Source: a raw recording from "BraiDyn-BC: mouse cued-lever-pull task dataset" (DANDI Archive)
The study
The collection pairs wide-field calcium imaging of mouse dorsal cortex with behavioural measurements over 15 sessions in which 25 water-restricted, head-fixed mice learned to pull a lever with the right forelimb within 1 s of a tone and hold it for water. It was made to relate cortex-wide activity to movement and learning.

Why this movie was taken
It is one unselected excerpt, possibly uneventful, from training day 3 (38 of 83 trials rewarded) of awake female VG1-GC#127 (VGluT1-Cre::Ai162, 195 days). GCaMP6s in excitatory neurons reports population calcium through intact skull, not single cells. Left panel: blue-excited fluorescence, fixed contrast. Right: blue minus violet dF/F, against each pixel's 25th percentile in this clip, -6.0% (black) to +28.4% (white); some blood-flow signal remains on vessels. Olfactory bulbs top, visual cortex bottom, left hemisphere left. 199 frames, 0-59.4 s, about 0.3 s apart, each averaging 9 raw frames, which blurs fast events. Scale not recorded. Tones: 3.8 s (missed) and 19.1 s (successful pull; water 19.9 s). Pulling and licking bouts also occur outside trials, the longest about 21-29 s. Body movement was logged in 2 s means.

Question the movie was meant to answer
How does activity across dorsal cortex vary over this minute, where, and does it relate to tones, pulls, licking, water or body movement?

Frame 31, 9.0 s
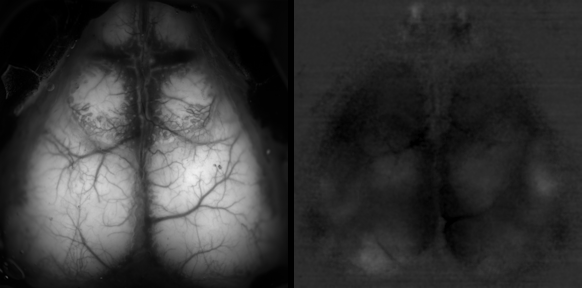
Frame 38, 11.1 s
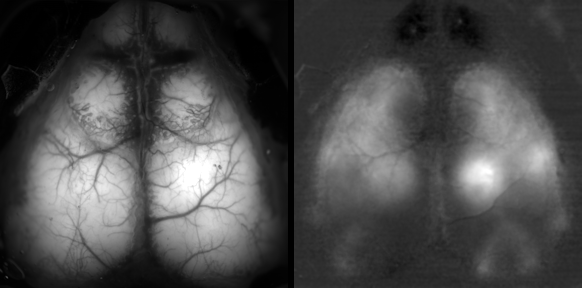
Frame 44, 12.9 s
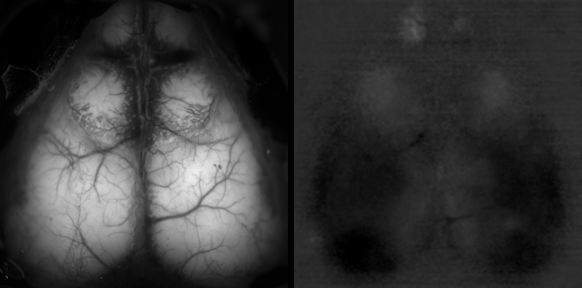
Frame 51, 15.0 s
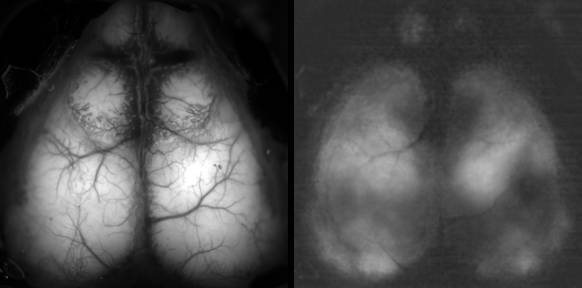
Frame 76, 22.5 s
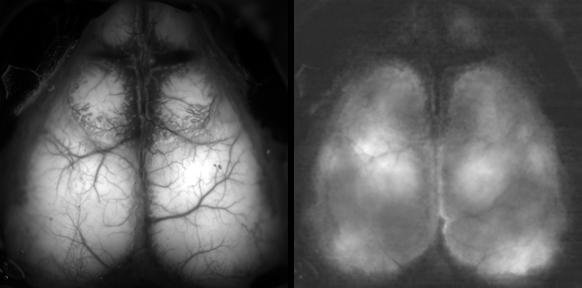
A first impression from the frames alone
Two near-complementary cortical states replace each other within about 2 s. At 16.8 s medial somatosensory cortex, visual cortex and both bulbs are active while anterolateral frontal cortex is below reference. By 18.6 s the frontal and far-lateral band is strongly active and medial parietal cortex is the quiet part. The maps are close to negatives of each other and no pull or lick is logged. This is more than global surge and silence: a limb/trunk network and a face/whisker network may compete through inhibition or thalamic gating. Independent movements in sequence are the simpler alternative.

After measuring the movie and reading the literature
Medial cortex dims as lateral cortex lights up
In one two-second stretch, the inner touch areas of a mouse's cortex faded while the outer and frontal areas lit up, but much of the cortex stayed active throughout, and in 41 of 44 comparable lateral surges in six clips the inner areas rose too, so these are not two states that regularly exclude each other.

What cannot be tested comes first: without face, whisker, paw or pupil traces, the cause of this event is inferred.

What is seen is real. Between 16.8 and 18.6 s medial somatosensory cortex falls from about 12-16% to 2-5%, while far-lateral cortex climbs to 22-24% and anterolateral frontal cortex to 8-11%, in both hemispheres. The uncorrected blue panel agrees and the image does not move, so subtraction and motion did not make it. The 25th-percentile reference of this clip explains why the frontal trough looks black. Averaging nine raw frames blurs order below 0.3 s, and one unselected minute can make a single sequence look like a rule.

'Near-complementary' is too strong: map correlation is +0.05, 44% of pixels are active in both frames, visual cortex does not switch off and the bulbs only dip.

The first reader's own refuting test is whether the patterns co-occur as often as they alternate. They co-occur far more: in 41 of 44 rapid lateral surges, over six movies from four mice, medial cortex rises too; in 3 of 44 it falls. Falls stay at 2-6 of 22-62 onsets across thresholds, and a larger lateral rise predicts a larger medial rise in 6 of 6 movies, even at high medial levels. Raw correlations are positive in 6 of 6 (0.34-0.78).

Several measurements go the other way. The medial decline paused at 13-15% over f55-58 and resumed exactly with the lateral rise. That fall is larger than the matched median, though 26% of matched frames fall as far. In the same mouse's day-5 clip, f71-75 shows a similar handover with an unusually steep medial fall (at most 4% of matched frames), followed by a drop everywhere. Both surges that met medial cortex above 10% came with a fall: 2 of 2, one mouse. Global-signal regression gives -0.60 here and -0.03 to -0.54 elsewhere, but it creates negatives by construction; joint activation exceeds chance only weakly here (p = 0.08) and not at all in rec_16130957.

I therefore favour successive, partly overlapping activations: a limb/body pattern after the lever bouts, then a lateral-frontal one, during high body movement (2.0, then 1.6). Competition is not supported, though a rare, level-dependent effect is not excluded.

The parts of the source paper read do not report this. PMC10592480 already shows behaviour-specific bilateral patterns and spontaneous frontal and lateral activity; what remains is one more instance and a count of its rarity.

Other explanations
1. Competition through inhibition or thalamic gating, about 8%. For: concurrent second medial drop in the main movie and a rare steep fall in rec_16130820; negative correlation after global-signal regression, -0.60 here (lowest 3% of same-distance pairs), -0.03 to -0.54 in the others. Against: 41 of 44 onsets; positive matched slopes in 6 of 6 movies; regression shifts correlations negative by construction. Mechanism untested: population calcium in excitatory cells shows neither inhibition nor thalamus.
2. Arousal or anticipation fluctuation, about 13%. For: the lateral pattern persists into the 19.1 s tone, with the longest half-width of 10 main-clip onsets (3.3 s). Against: not seen before the 3.8 s tone in this clip; pupil untested.
3. Blood flow, motion or processing, under 4%. See the blue-only and shift checks.

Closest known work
Nearest opened: PMC10592480 (passages), wide-field imaging in awake, spontaneously behaving mice. Same: different behaviours light different areas (hindpaw and visual in locomotion; mouth and paw areas in grooming; broader sensory areas in startle or twitch); bilateral spontaneous activity in anterolateral frontal, lateral somatosensory and visual cortex at rest; anterolateral frontal cortex desynchronises from posterior regions in sustained rest. Differs: wheel, no lever task, 10-s correlation windows. Left as new: only one described 2-s handover in a lever task, and the count of how seldom it occurs (3 of 44).
PMC5328594 (opened): repertoire of cortex-wide motifs, awake and anaesthetised, tied to single-neuron spikes; does not test this pair in the passages read.
PMC7179949 (opened): decomposition method; no opposition result in the passages read.
PMC12779545 (not opened; abstract): movement signals structured across brain areas.
Musall et al. 2019 (PMC6768091) is cited by the source but could not be opened.

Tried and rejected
Maps as negatives: r +0.05. Global-signal-regressed correlation as proof: biased negative, and weak (-0.03 to -0.35) in 4 of 6 movies. Template recurrence, medial map then lateral map at 1.8 s with r>0.6: only within the event itself, 0 in the other two same-mouse movies, but it misses the visible handover at rec_16130820 f71-75, so it is insensitive; the +0.46 to +0.48 weight correlations use overlapping templates. 'The medial fall began first and was the slowest' and 'regression to the mean explains both exceptions': withdrawn after a check. Other-mouse regions sit at the same pixels without atlas registration; medial seed maps land on bilateral patches, so placement is approximate. All ten searches used.

